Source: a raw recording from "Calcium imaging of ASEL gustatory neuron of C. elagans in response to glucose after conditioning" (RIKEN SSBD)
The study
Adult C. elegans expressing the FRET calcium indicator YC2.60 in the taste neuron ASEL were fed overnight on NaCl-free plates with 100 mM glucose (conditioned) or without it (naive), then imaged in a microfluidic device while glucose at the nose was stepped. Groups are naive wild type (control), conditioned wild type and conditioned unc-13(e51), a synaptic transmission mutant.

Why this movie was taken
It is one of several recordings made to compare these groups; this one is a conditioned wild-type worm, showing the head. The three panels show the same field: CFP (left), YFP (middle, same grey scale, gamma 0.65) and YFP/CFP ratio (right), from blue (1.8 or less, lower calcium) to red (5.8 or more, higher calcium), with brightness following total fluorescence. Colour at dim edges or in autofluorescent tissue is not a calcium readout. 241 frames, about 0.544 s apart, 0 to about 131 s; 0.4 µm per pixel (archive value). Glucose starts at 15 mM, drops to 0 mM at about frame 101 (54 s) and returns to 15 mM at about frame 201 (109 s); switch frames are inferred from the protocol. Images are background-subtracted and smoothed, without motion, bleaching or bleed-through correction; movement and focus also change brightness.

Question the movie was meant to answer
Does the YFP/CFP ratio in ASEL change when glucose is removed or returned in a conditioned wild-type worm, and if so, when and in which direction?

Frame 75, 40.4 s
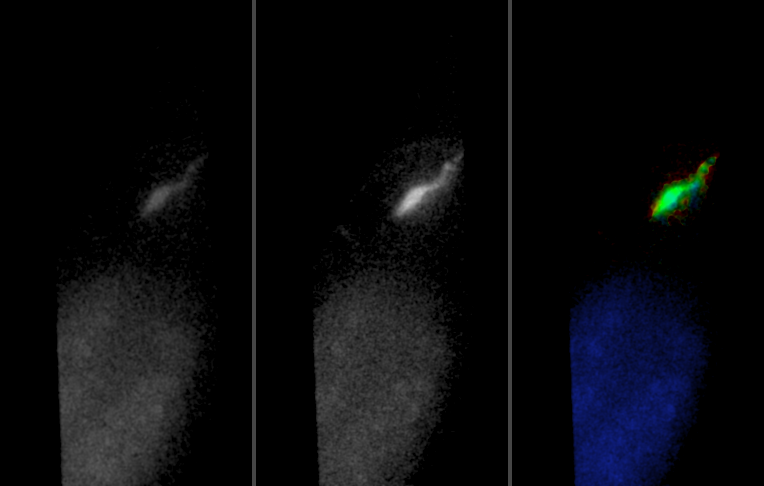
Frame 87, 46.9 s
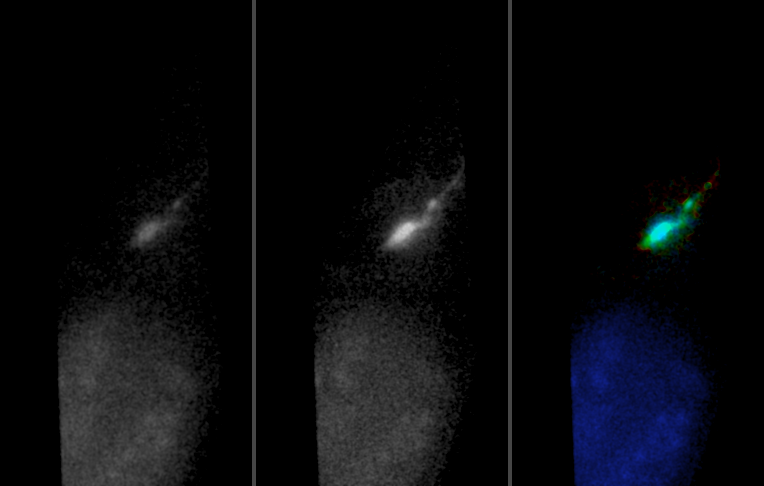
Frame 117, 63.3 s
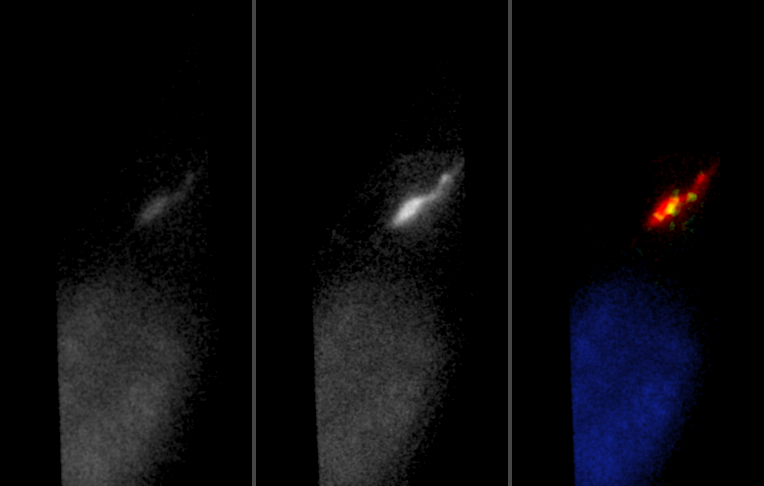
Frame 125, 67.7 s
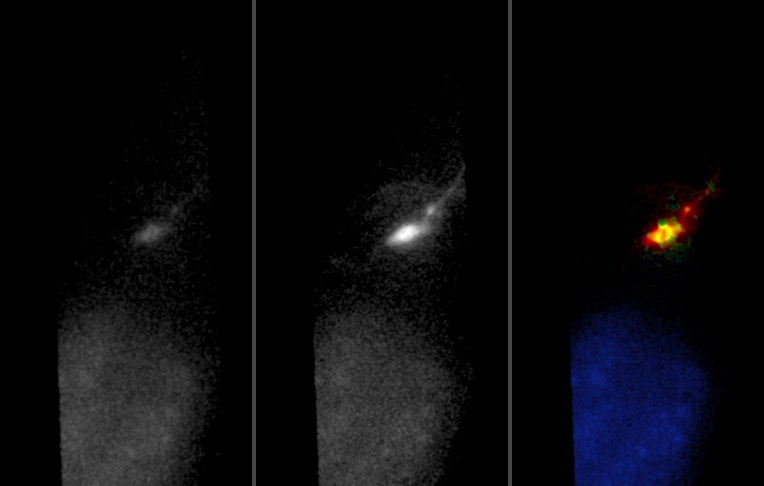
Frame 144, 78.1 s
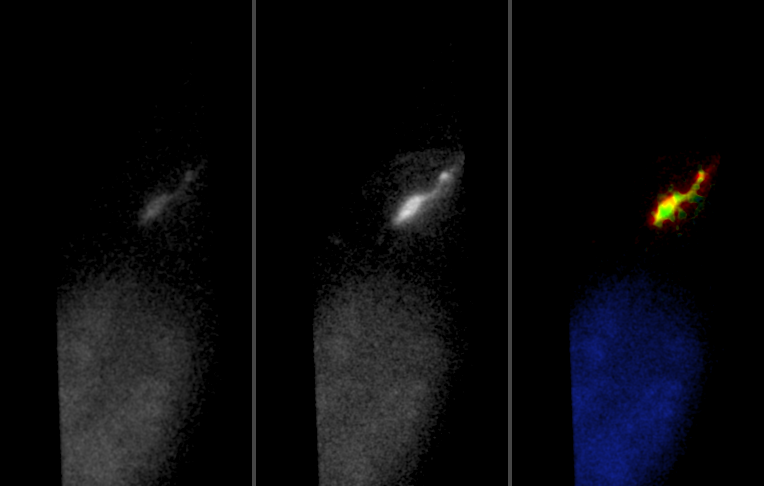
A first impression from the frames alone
ASEL calcium rises when glucose is removed, an off-response in a cell known for salt on-responses. Frames: the soma ratio is about 2.5 just before removal, starts up at the inferred switch (54.6 s), passes 4 by 55.1 s and nears the top of the scale by 56.8 s. YFP rises while CFP falls, and the presumed intestine's ratio stays low. Established: ASEL is depolarised by rising NaCl through cGMP signalling and TAX-2/TAX-4 channels. Inference: removal of glucose, or of something that changes with it, depolarises ASEL. ASEL could have a separate glucose pathway of opposite sign, or it could read osmolarity or flow. The direction is the surprise, and it is the clearest event in the movie.

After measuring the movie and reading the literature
Taste neuron switches on when glucose is removed
In six of six worms examined, calcium in the salt-tasting neuron ASEL rose within about two seconds of the switch to glucose-free fluid, a response the source paper already reports as its own finding.

Two limits come first. The dataset has no mock switch and no ASER recording, so these movies cannot show that glucose itself, rather than something else in the new fluid, drives the response. The switch frame is also inferred from the protocol.

ASEL is one of a pair of salt-taste neurons, known to respond to a rise in NaCl and not to a fall. With glucose it does the opposite. In this movie, when glucose is withdrawn, the soma YFP/CFP ratio climbs from about 2.6 to 5.7 in about five frames and averages 5.4 over the next ten seconds. YFP rises as CFP falls, and tissue away from the cell does not follow. The step is about three times the largest seen at the null frames. Calcium stays high through the low-glucose period and falls when glucose returns. The first reader's description is accurate, though its window stops at the onset.

The onset is seen in six of six worms: three conditioned wild type, two naive and one conditioned unc-13. The later behaviour is less uniform. The rise lasts in five of six; in naive 6 it has mostly decayed before glucose returns, and the fall on return is marginal there.

Movement deserved a second check. The soma shifts by 8 to 16 pixels across the switch in all six worms, and before the switch the ratio partly follows position. Correcting for position leaves the step in all six, and the shifts differ in direction. Movement therefore does not explain the rise, but the shift means a mechanical effect of the switch cannot be dismissed from the pixels alone.

The best explanation is that loss of glucose activates ASEL. What is seen is calcium rising at the switch; the cause, the receptor and whether ASEL senses glucose directly are untested here. The buffer was adjusted to 350 mOsm with glycerol, which argues against osmolarity but leaves a rise in glycerol possible. The paper reports ASER silent to the same change, which argues against flow. It leaves peptide signalling and other glucose-sensing cells open. I claim no effect of conditioning, because the comparison depends on the baseline chosen.

None of this is new. The dataset belongs to PMC10503759. Its abstract states that ASEL activity increases when glucose decreases, its Results describe the lasting rise, the fall on return and the unc-13 result, and Fig 2C, by its caption, plots this time course. The finding is real, and it is the source paper's own.

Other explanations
(a) Movement, focus, bleaching, ROI or display artefact. For: an 8-16 px shift at the switch in 6 of 6 and a position-dependent baseline. Against: channels move in opposite directions in 6 of 6; correction for position does not remove the step; shifts differ in direction; distant tissue does not rise in the 5 movies with enough of it (unc-13 8 not testable). About 2%.

(b) Osmolarity. Against: buffer set to 350 mOsm with glycerol; ASER reported silent. For: the text does not say the two buffers were matched separately. About 3%.

(c) Glycerol onset. If the buffers were matched, glycerol rises as glucose falls (my inference). No test found in the passages read. About 4%.

(d) Flow or pressure. For: the soma shifts at the switch, and I found no mock switch (a search for "mock" returned nothing). Against: in 5 of 6 the response outlasts the switch and the return switch clearly lowers the ratio; ASER reported silent. About 3%.

(e) Relay from other cells, a question about route and compatible with glucose as the stimulus. Against: the one unc-13 worm responds, as does the paper's group. For: the paper leaves peptides and other glucose-sensing cells open. About 25%.

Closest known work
PMC10503759 (opened): same dataset, cell, stimulus, direction and time course, and same contrast with ion on-responses. Nothing is left as new; this movie is evidently one of its replicates.

PMC6333676 (opened): ASEL responds to a NaCl upstep and not to a downstep, consistent with Suzuki 2008. Same cell, opposite sign, different stimulus.

PMC5399755 (opened in part): osmotic upshifts activate URX, and the slow aversion needs TAX-2. Different cells and stimulus; bears only on the osmotic rival.

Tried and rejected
Tested as artefacts and rejected: ROI threshold, local background, distant tissue as internal control, saturation, duplicate frames, steps at other times, and a position regression in all six movies.

Excerpting or processing as a cause: the movies are continuous, at every frame, with no projection over time; I used the separate CFP and YFP panels, not the colour panel. Frame-by-frame background subtraction could bias a ratio, but the local-background ROI gives the same step. The absolute ratio is approximate because there is no bleed-through correction and panels are 8-bit.

My first draft said the soma hardly moved and called the response sustained in general; a check corrected both.

The distant-tissue control failed in unc-13 8 (32 pixels).

Conditioning: late ratio over frames 1-100 was 1.58, 1.34, 1.20 (conditioned WT), 1.49 (unc-13), 1.12, 1.08 (naive). Against this, with frames 96-100 as baseline naive 5 (1.65) exceeds two of three conditioned WT (1.48, 1.41). I claim no conditioning effect from these movies.

Searches for another report of a sugar off-response in ASEL gave only the source paper.

